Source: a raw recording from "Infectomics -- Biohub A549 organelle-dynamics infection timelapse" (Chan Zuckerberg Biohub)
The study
Live A549 human lung adenocarcinoma cells carrying fluorescent reporters are filmed on Mantis, a correlative label-free and light-sheet microscope, in three conditions: uninfected (well B2), dengue virus at MOI 5 (B3) and Zika virus at MOI 5 (B4), 81 fields each. Stated seeding density is 200,000 cells.

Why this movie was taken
It is one field of the dengue well, from a collection made to follow cell and organelle dynamics during infection; it was not chosen for what it shows and may be uneventful. Left panel: fluorescence, green = CAAX-mScarlet (plasma membrane), magenta = H2B-IFP (nucleus). Right panel: label-free phase of the same field, one plane. There are 11 frames, 120 min apart, from 5 h to 25 h after infection (taking the archive's 'hours post perturbation' as the first frame); 0.260 µm per pixel. Virus was added before filming. No channel reports which cells are infected. Fluorescence is a projection that may not span the full cell depth, shown at gamma 0.7 with fixed contrast; bright parts can saturate. Bleaching, drift and focus are uncorrected. Fields of one well can overlap, so they are not independent replicates.

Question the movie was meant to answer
How, if at all, do the shape, membrane, nuclei and number of cells in a dengue-exposed well change over these hours, and does this differ from uninfected cells?

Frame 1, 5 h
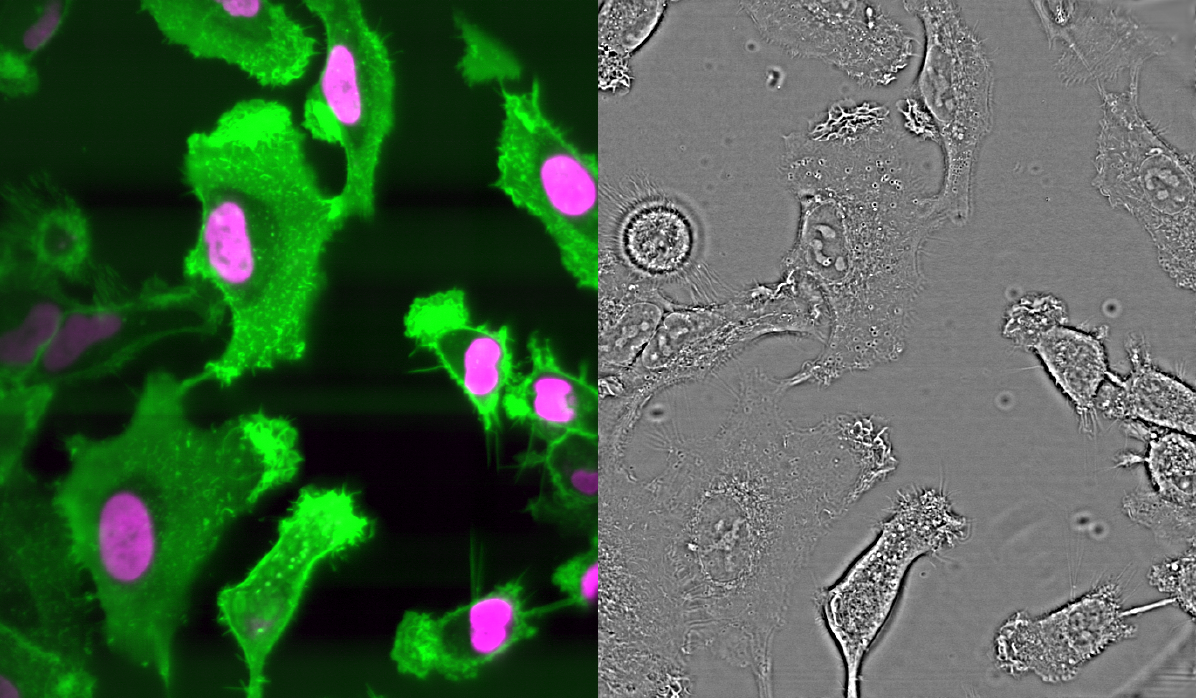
These are A549 cells, a lung carcinoma epithelial line that migrates readily when sparse. CAAX-mScarlet is held in the inner leaflet of the plasma membrane by a lipid anchor, so it brightens where membrane is folded or stacked, while H2B-IFP marks chromatin. From other work, dengue virus enters by endocytosis, fuses from acidified endosomes and replicates on remodelled ER, usually releasing progeny from about half a day onward. The movie asks whether that hidden programme alters cell shape, membrane, nuclei or number. At 5 h infection would still be early, and no marker tells us which cells carry virus.

The cells are subconfluent and look polarized. Several push out ruffles at one end, where dense CAAX signal matches crumpled folds in phase, and one elongated cell trails a thin tail, probably as actin drives its front forward. CAAX-positive puncta inside it may be endocytic vesicles. Broad, flat cells with oval nuclei and clear nucleoli sit near compact cells with brighter, indented nuclei; such variation is common in A549 and need not mean infection. One rounded cell is ringed by fine retraction fibres and shows little H2B, so division, poor attachment and dying all remain possible. Uneven brightness probably reflects reporter expression and, in part, illumination.

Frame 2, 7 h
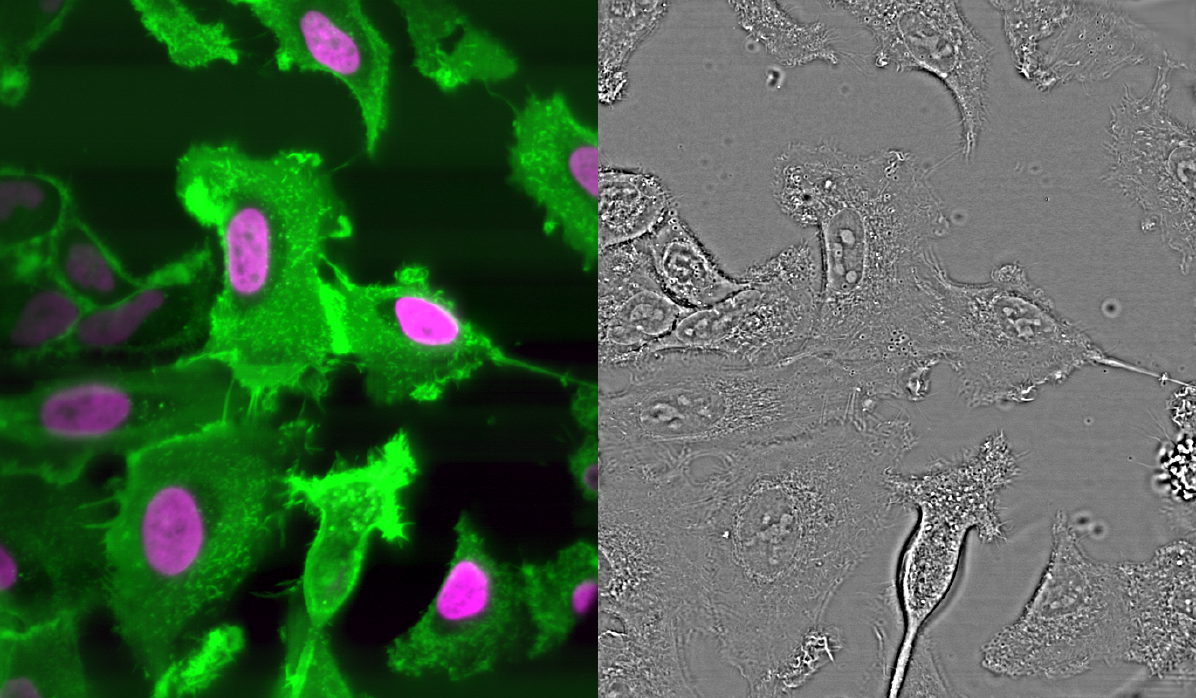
The cells are mainly spreading and migrating. Two compact cells seem to have flattened: the one beside the central cell now has a broad lamella and a smooth oval nucleus instead of an indented one, and the lower one has also widened. Adhesion and actin tension probably pull the nucleus flat as a cell spreads, so those indentations probably reflected compact shape rather than viral damage. The spread cell keeps a thin tether toward its former neighbours, and dense CAAX signal where it meets the central cell suggests overlapping or folded membrane.

The rounded cell is gone, and two compact cells with dim H2B now lie side by side near its place. It most likely divided, making death or poor attachment less likely, though the division fell between frames. The elongated cell's front has widened into two ruffling lobes with CAAX vesicles clustered behind, perhaps macropinosomes or recycling endosomes. A granular, rounded cell at the field edge could be dying or dividing. Nothing here points specifically to dengue.

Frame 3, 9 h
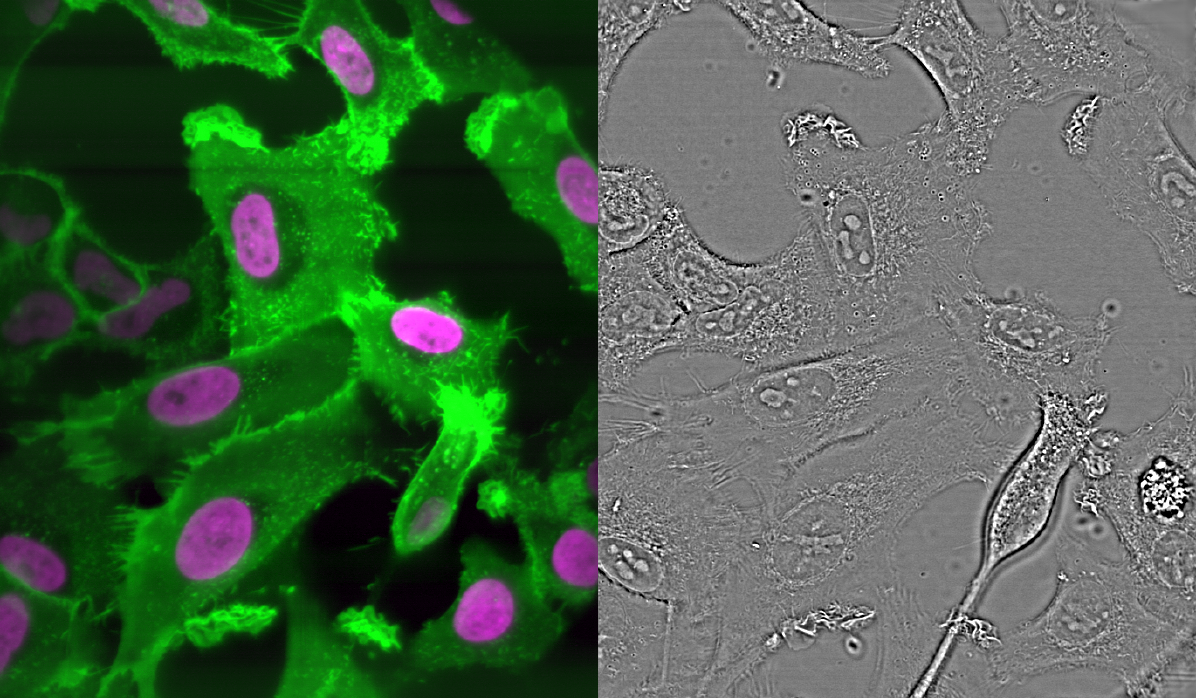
The cells are closing gaps by migrating and ruffling, with no clear cytopathic change. The elongated cell has driven its dense, CAAX-rich front to the edge of the spread cell, carrying its dim nucleus at the rear and keeping its long tail. Probably actin polymerization pulls the front ahead while rear adhesions release slowly. The spread cell has lost its tether, leaving a few short fibres at that edge, which fits detachment and retraction. Two broad, flat cells have advanced toward it, and the upper cell's tapered end has widened into a ruffling lamella that meets the central cell. Crumpled folds in phase match CAAX-rich ruffles at several free edges, common in motile A549 cells.

Nuclei of the well-spread cells remain smooth with distinct nucleoli, while those in the crowded reporter-dim group are bent or waisted where cells press together. The granular rounded body persists over a flat cell without clear CAAX or condensed H2B signal, making a dead remnant likelier than mitosis, unless it lies outside the projected depth. Its cause is unknown.

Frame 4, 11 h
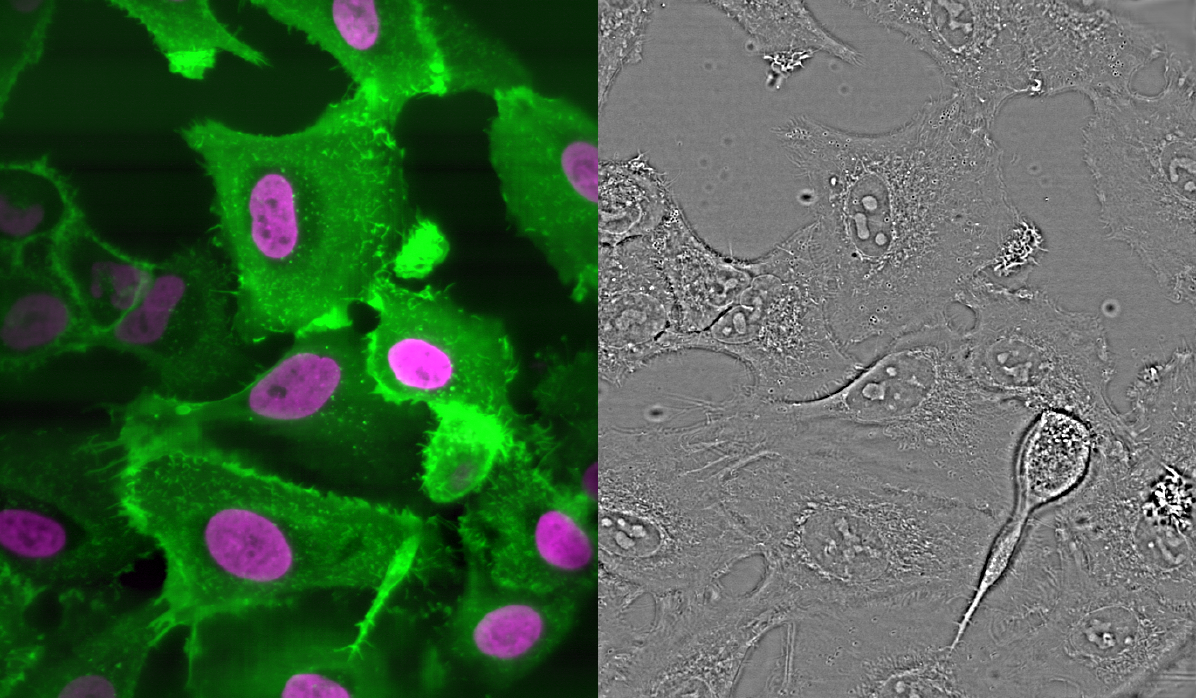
The cells keep migrating, and several rears now catch up with their fronts. In the elongated cell the front has stalled against the spread cell, while its body has shortened into a rounded bulb, its dim nucleus has moved forward, and the tail's end, previously beyond the field, has been drawn in. Rear adhesions probably released under actomyosin tension. Contact may have checked the front. Phase shows an unbroken neck to the CAAX-dense tail, so the fluorescence gap there probably reflects projection depth rather than severing.

The middle flat cell has carried its nucleus about one nuclear length toward the spread cell, leaving a narrow, concave rear that looks under tension. The central cell has lost its upper ruffle, and a new dense ruffle stands off its opposite side, probably on a thin lamella, suggesting a change of polarity.

One nucleus in the crowded reporter-dim group, probably a daughter from the early division, has folded into a hook against its neighbour, perhaps from crowding. Other tracked nuclei remain intact and uncondensed, and the granular body persists. At 11 h, infection may be replicating unseen, but these changes also fit ordinary A549 motility.

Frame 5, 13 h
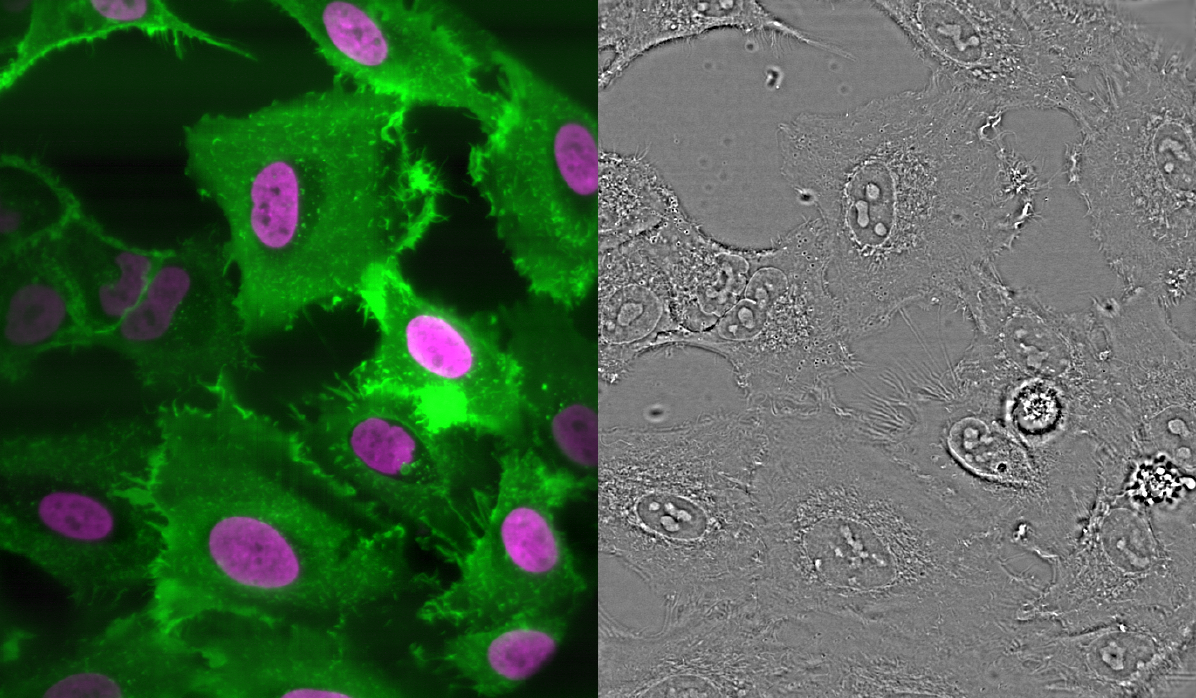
Contraction dominates this interval: two neighbours have pulled in while others keep spreading. The middle flat cell has probably drawn its body past the underside of the spread cell, since its nucleus is gone from its old place and a compact, CAAX-dim cell with similar H2B now sits about 27 µm further along, with retraction fibres spanning the vacated ground. As at 7 h, compaction comes with an indented nucleus, probably because flattening tension fell; a small CAAX-ringed vesicle sits beside the notch.

The elongated cell has probably lost its tail and collapsed into the granular, CAAX-dense sphere against the spread cell. It is smaller than the earlier bulb and shows no clear nucleus, which leans toward dying, though mitosis or chromatin outside the projected depth remains possible. Viral killing cannot be inferred from one such cell.

The central cell's ruffle now joins a broad lamellar edge, supporting the earlier polarity reading. The nuclei of well-spread cells stay smooth, but in the reporter-dim group the hooked nucleus is now a deep C beside a waisted neighbour.

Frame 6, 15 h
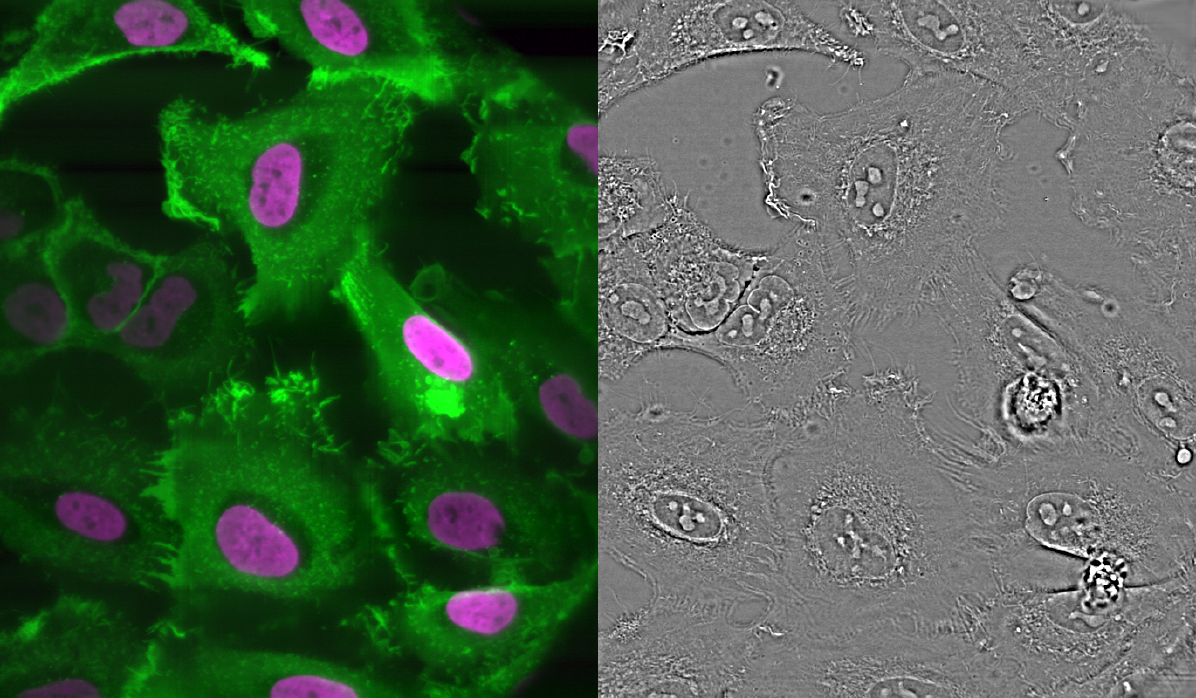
Contraction gives way to renewed spreading as the cells redistribute their protrusions. The compact cell has probably moved another 29 µm, ending farther from the spread cell, judging by its dim H2B, and retraction fibres mark its former ground. It has flattened, its nucleus widening from about 190 to 250 µm² and notched on only one side, which supports the link between compaction and indentation. The flat cell beside it now ruffles into the vacated space.

The central cell has replaced its ruffle with one on the opposite side, facing open substrate, so its 11 h polarity was transient. The spread cell has narrowed along with its nucleus; CAAX-rich ridges along its tapered end suggest membrane folding under axial tension.

The granular sphere remains against this cell without clear H2B signal. Two more hours without respreading or visible division favour death, and CAAX-bright vesicles around it could reflect engulfment. The older granular body now lies at the border between the formerly compact cell and its lower neighbour, so neighbours probably drag such remnants along. One tracked nucleus near the lower edge has probably left the field. Other visible nuclei remain uncondensed, so widespread killing is not evident.

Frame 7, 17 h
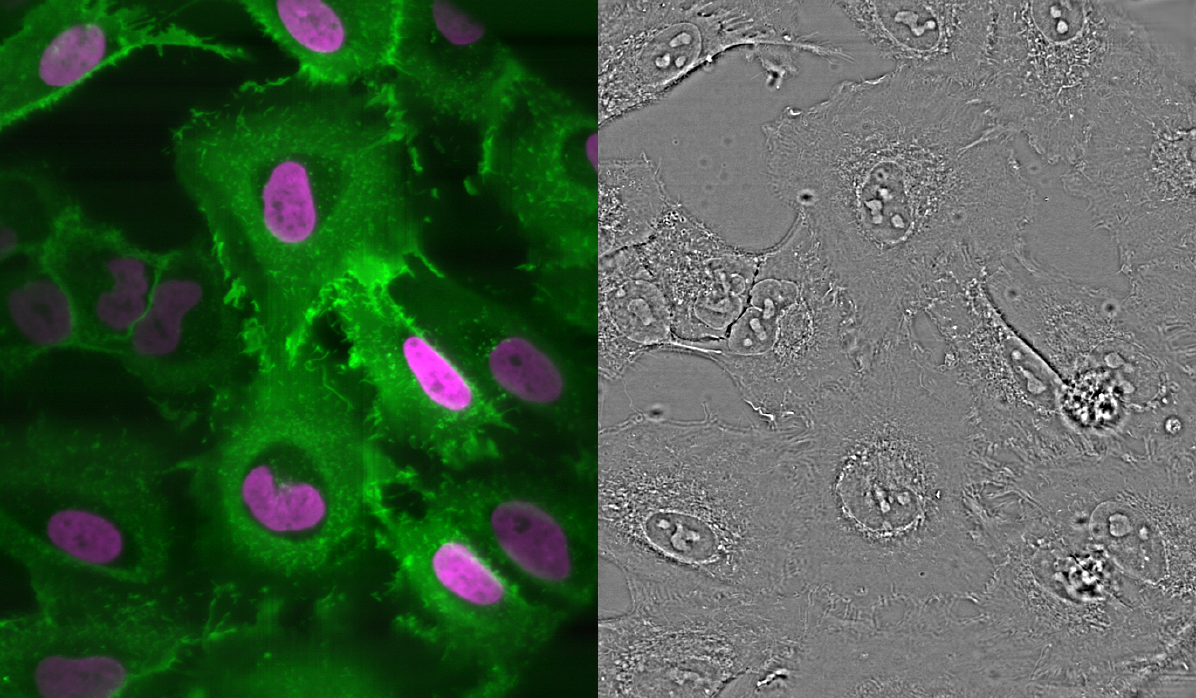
The flat cell below the central cell pushes its front forward, closing a gap of about 20 µm: its dense 15 h ruffles are gone, and a long CAAX-positive lamella now meets or overlaps the central cell near the spread cell's tapered end. Its oval nucleus has become a kidney shape, with CAAX puncta in a deep notch facing the front. Probably the centrosome and Golgi or recycling vesicles press there. Viral remodelling of nearby ER is possible, but unmarked. Because this cell is extended, the notch shows that compaction cannot explain every indentation.

The spread cell's CAAX ridges have given way to a ruffled edge, yet its nucleus has narrowed further, to about 2.4 times as long as wide, so axial tension probably persists. The granular sphere persists in phase and has shifted toward a second dim-H2B cell, one that came in from the field edge and is not the formerly compact cell. The sphere's dense CAAX signal has fallen to the level around it. Membrane breakdown in a dead cell, perhaps during engulfment, could explain this, as could leaving the projected depth. A cell at the upper field edge, above the reporter-dim group, has retreated by about 22 µm, trailing a thin process. Visible nuclei remain uncondensed.

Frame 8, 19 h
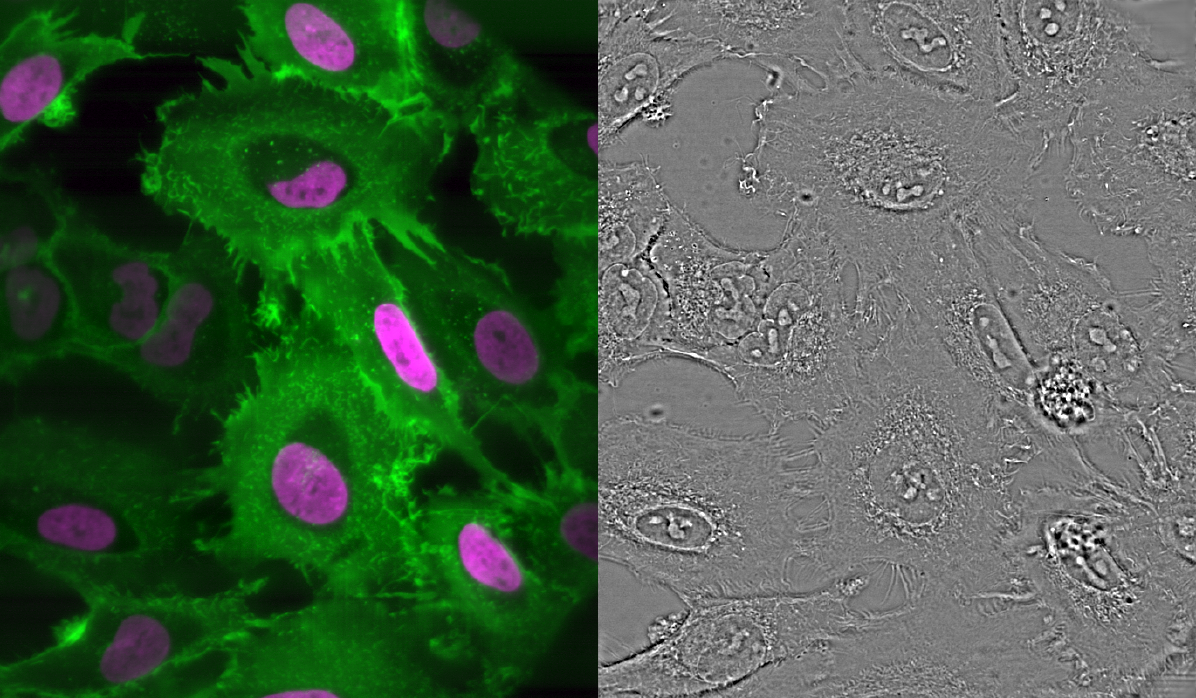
The central cell and the flat cell below it pull apart, and their nuclei swap shapes. The central cell has shortened into a broad disc, with spiky retraction fibres pointing toward the vacated ground, while the flat cell has withdrawn most of its 17 h front. Actomyosin contraction after the adhesions let go is the likely cause.

The flat cell's kidney-shaped nucleus is oval again, with CAAX puncta now overlying it. The central cell's nucleus has become a crescent, its hollow facing a CAAX-poor zone that phase shows packed with granular organelles. Organelles or a shifting centrosome probably press on each nucleus in turn. Recovery within 2 h argues against fixed nuclear damage, though it cannot exclude infection.

The spread cell has stretched, its nucleus lengthening slightly from about 25 to 28 µm at much the same width, and it extends a thin process past the granular sphere. The sphere again lacks clear CAAX signal, supporting a dead remnant. Dense ruffles form on the flat cell's side nearest the lower neighbours. Visible nuclei remain uncondensed, with no clear cytopathic change.

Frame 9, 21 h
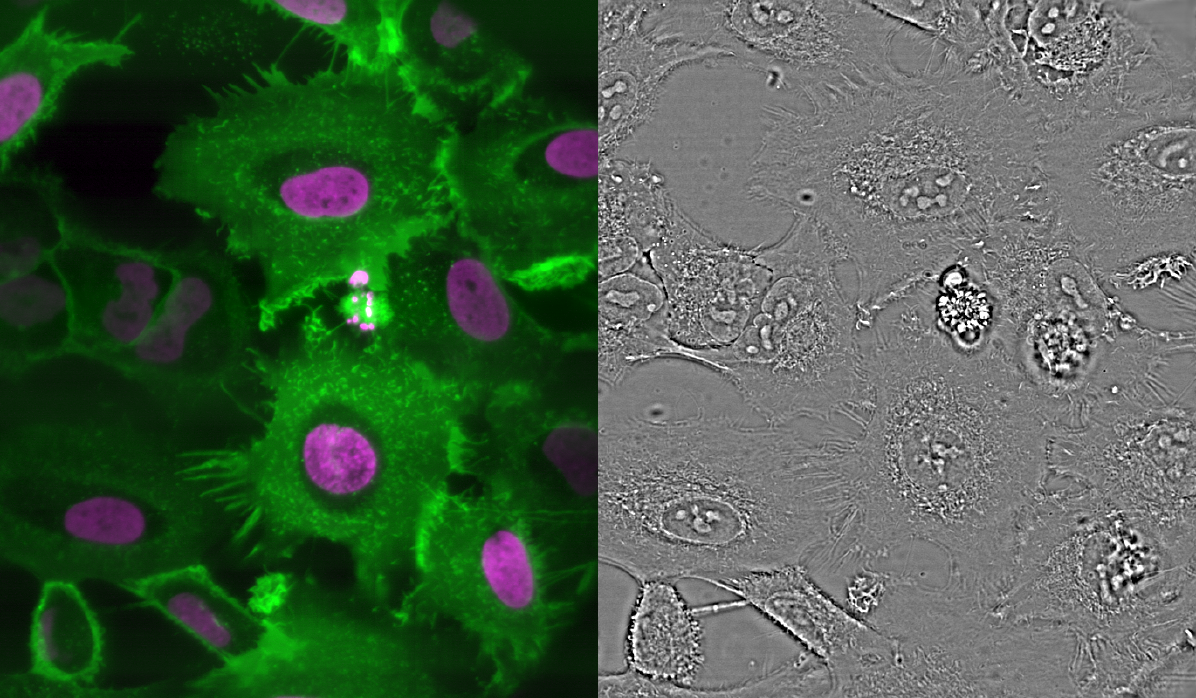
The spread cell has most likely died by apoptosis within this 2 h interval. Its elongated, intact nucleus and stretched body are gone, and near their place sits a shrunken, blebbed body with dense CAAX signal and H2B packed into separate bright beads. Scattered, rounded chromatin fits nuclear fragmentation better than mitosis, probably with caspases and nucleases dismantling the nucleus while actomyosin contraction drives rounding. Dengue can trigger apoptosis, but without an infection marker this death cannot be attributed to it.

The flat cell below the central cell may be preparing to divide: its nucleus has rounded and its H2B has turned coarsely mottled, as in early prophase condensation. At the lower edge, two dim-H2B cells joined by a thin strand occupy the area where one cell lay. The strand carries a bead near its middle, like a midbody, so they are very probably daughters, although the division fell between frames.

The older granular sphere now overlies the dim-H2B neighbour beside its nucleus, consistent with engulfment or surface attachment. The central cell's crescent nucleus has become nearly oval, again showing reversible deformation.

